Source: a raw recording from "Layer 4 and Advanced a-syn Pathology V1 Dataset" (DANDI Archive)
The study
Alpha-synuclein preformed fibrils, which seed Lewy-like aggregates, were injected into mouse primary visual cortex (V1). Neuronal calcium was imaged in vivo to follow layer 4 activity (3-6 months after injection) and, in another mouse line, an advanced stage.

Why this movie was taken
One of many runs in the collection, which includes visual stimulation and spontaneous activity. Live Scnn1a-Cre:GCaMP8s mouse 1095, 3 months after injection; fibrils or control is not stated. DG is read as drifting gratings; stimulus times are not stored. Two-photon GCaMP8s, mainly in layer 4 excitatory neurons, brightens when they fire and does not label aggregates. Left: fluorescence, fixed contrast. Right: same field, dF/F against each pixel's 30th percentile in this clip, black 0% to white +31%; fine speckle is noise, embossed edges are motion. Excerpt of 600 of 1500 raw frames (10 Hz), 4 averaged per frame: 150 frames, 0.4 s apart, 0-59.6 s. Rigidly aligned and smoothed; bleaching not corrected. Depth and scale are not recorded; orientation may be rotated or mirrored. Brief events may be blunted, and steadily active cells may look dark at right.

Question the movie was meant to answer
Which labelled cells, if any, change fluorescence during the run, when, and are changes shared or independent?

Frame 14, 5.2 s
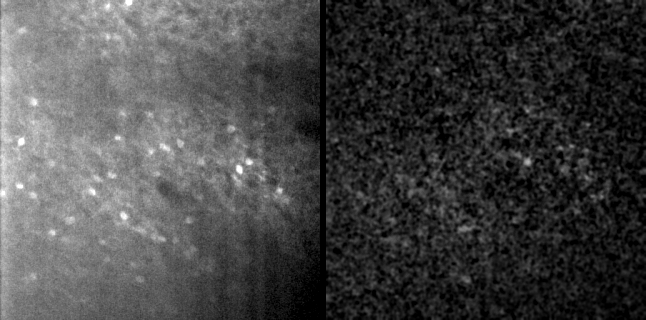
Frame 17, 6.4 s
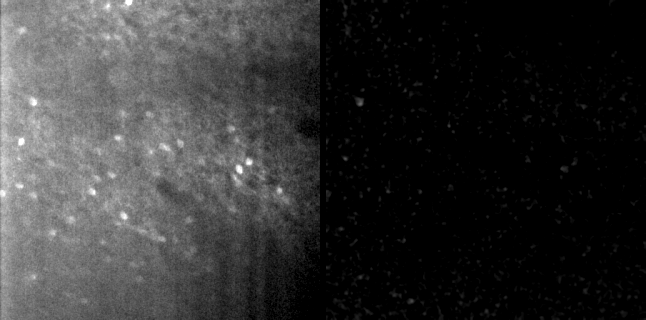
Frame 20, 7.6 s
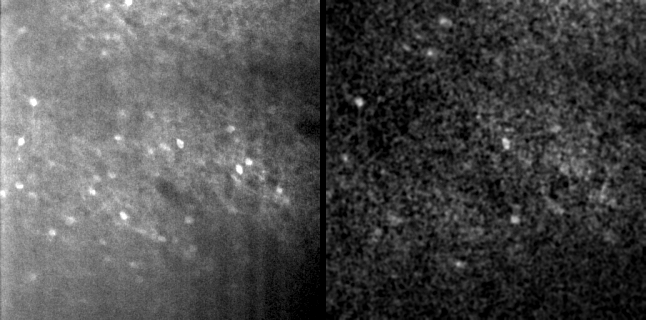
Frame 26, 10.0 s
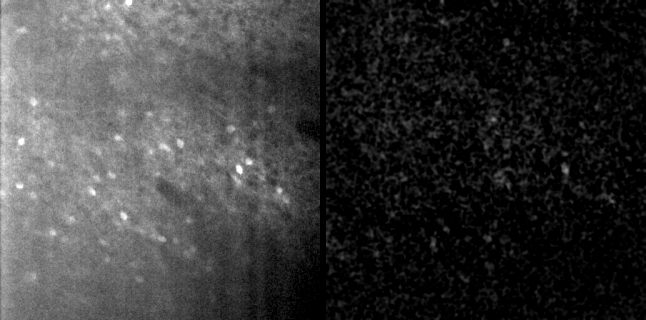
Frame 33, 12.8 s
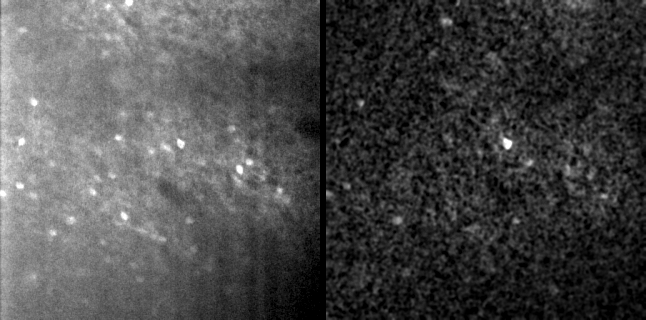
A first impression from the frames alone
Possible hidden cadence of about 4 s in tissue signal and in several neurons. The notes call the spacing irregular, but many shared rises they list fall near a 4 s grid: 7.6, 11.6, 15.6, 19.6, 23.6, 27.2, 31.2, 43.6, 48.0, 52.0 and 56.4 s. Many deep troughs fall about 2-3 s into the cycle: 6.4, 10.0-10.8, 14.0, 18.4, 42.4-43.2, 50.8 and 54.4 s. Most middle-neuron events (7.6, 16.0, 20.0, 23.6, 32.0, 56.4 s) also fit, with 12.8 s an exception. A repeating grating presentation of about this period would produce this, as would an intrinsic slow rhythm. Counter-examples exist: rises at 5.2 and 25.6 s, the trough at 20.4 s and the dark frame at 56.0 s. The grid was found after the fact from selected frames, so this is a hypothesis.

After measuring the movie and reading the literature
Neurons follow a hidden four-second stimulus clock
In this grating recording about a third of the active cells measured (15 of 46) in a mouse's visual cortex follow a four-second cycle that is clear in 3 of 4 grating recordings and in neither of 2 spontaneous ones, most likely the unrecorded timing of the gratings.

A grating shown at regular intervals should leave its rhythm in V1 neurons. The first reader suspected one of about 4 s from hand-picked brightenings of the whole tissue. The deciding evidence, the stimulus log and full raw run, is missing, so the cause below is inference; the rhythm itself is measured.

Judged on tissue alone, the suspicion stays weak. The diffuse signal correlates with itself at 4.0-4.4 s (0.27-0.30), but no spectral peak survives a search (p = 0.65), block permutation gives p = 0.13, and several listed rises are near average. In this mouse part of the diffuse swing may even be added light, because it is nearly as large in dark tissue as in bright.

Cells are more convincing. After subtracting each cell's surroundings, 15 of 46 follow 0.25 Hz, against 1-4 at other frequencies. Mean power is 2.8 times the flanks and non-cell patches give about 1. It ranks first of 85 frequencies and holds in both halves. Motion explains 3% of the diffuse variance. The effect is modest, about 2% dF/F in a typical cell.

Movies not used to form the idea agree in part. Another grating run of this mouse (9 of 49 cells) and one from mouse 1807 (8 of 60) carry the line; mouse 1149 is marginal (5 of 60), and there non-cell patches are as rhythmic as cells. Two spontaneous runs do not (0 of 35, 2 of 60), although an added 0.25 SD sine would have been seen. Only one mouse offers a direct grating-spontaneous contrast.

I infer a 4.0 s trial. Timing from run start agrees within 0.33 s for the diffuse signal in three of four grating runs, which chance could give about 8% of the time; mouse 1807 is out of step. An intrinsic rhythm would have to share one exact period between animals and vanish without gratings. Monitor light could add to the diffuse signal but cancels in surround-subtracted cells. Averaging four raw frames and excerpting could alias a faster rhythm or blunt responses; identically processed spontaneous clips lack the line, and its file-time phase differs between movies, so encoding is an unlikely source. A 32 s recurrence hinting at eight ordered directions is not confirmed elsewhere.

The record gives no period and no paper was found. Grating-driven cell and neuropil responses are established (PMC5519560; PMC7092962). This is an ordinary visual response whose value is practical: a likely stimulus period can be recovered from the images. It says nothing about alpha-synuclein, because injection status is not recorded.

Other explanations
Monitor light reaching the detector (about 0.06 as the sole cause; quite possible as part of the diffuse signal in mouse 1095). For: additive component in both 1095 DG runs (intercepts 17.5 and 12.0), larger relative swing in dark tissue (2.2 v 1.25%; 2.0 v 1.1%), pixel noise strongly at 0.25 Hz (12.4x, 8.7x). Against: other fluctuations show a similar dark-tissue bias, also in spontaneous 1095, so the dark level may simply be misestimated; additive light cancels in surround-subtracted cells; 1807 has cells locked without a diffuse line. It too would be a stimulus clock.

Intrinsic slow rhythm (about 0.04). For: broad diffuse bump at 0.27-0.30 Hz in spontaneous 1095. Against: 0 of 35 of its cells at 0.25 Hz.

Motion, focus, aliased breathing, averaging or encoding (about 0.03). For: sharpness has 0.25 Hz power; in 1149 and 1807 DG brightness follows sharpness (-0.70, -0.79); 4 s is exactly 10 output frames. Against: motion explains 3% here; spontaneous clips processed identically lack it; peaks fall at different file times (0.52, 1.35, 1.49, 2.86 s), unlike a codec cycle. Aliasing from raw data cannot be tested.

Post hoc chance: plausible for the reader's diffuse times, unlikely for cells, which repeat in movies not used to form the idea.

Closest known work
Nearest: PMC5519560 (opened), two-photon imaging in mouse V1 L2/3; gratings of 0.5-0.6 s with 1.5 s gray intervals drive both neuropil and cells, neuropil more reliably. Same: shared diffuse and cell responses to repeated gratings. Differs: L2/3, about 2 s cycle, known stimulus times, no fibrils; here cells carry the line more clearly than diffuse tissue. What is left as new is only an inferred 4.0 s trial period for this dataset.

PMC7092962 (opened): around 90% of mouse V1 layer 4 neurons respond to gratings. Differs: 6.5 s stimulus, 13 s blank.

PMC8397766 (opened): 12 directions in order, 2 s on and 4 s gray, a 6 s cycle, not 4 s. I have no evidence it is the same group.

PMC8643497 (opened): alpha-synuclein seeding, GCaMP6s in S1 L2/3, whisking rather than gratings; no 4 s rhythm in the passages read.

PMC6971207 (not opened, abstract): layer 4 calcium imaging with phase-reversing gratings.

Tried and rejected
Rayleigh test across ROIs: rejected, because 1159 spontaneous also gives p = 0.001. The in-phase count is likewise not specific: 43 of 60 in 1159 spontaneous.

Independent circular shifts: replaced by joint block permutation, which keeps cell-cell correlation.

Lag-4 s autocorrelation of diffuse signal as a replication: 1095 second DG gives -0.07 and 1807 DG -0.25, so only main and 1149 (0.23) show it, although the second 1095 DG has a 0.25 Hz line (block p = 0.037).

32 s sequence (8 directions x 4 s): in the main movie patterns recur at 32 s (0.19, p < 1/300) and 30% of ROIs exceed r = 0.3 v 0-15% at 24, 28, 36 s. Second 1095 DG 0.01 and 1807 0.04 do not; 1149 0.11 but also at 36 s; spontaneous runs give small p at other lags. Unproven lead.

0.5 Hz diffuse line: harmonic or aliased faster rhythm, unresolved; a 0.55 Hz peak occurs in the spontaneous run.

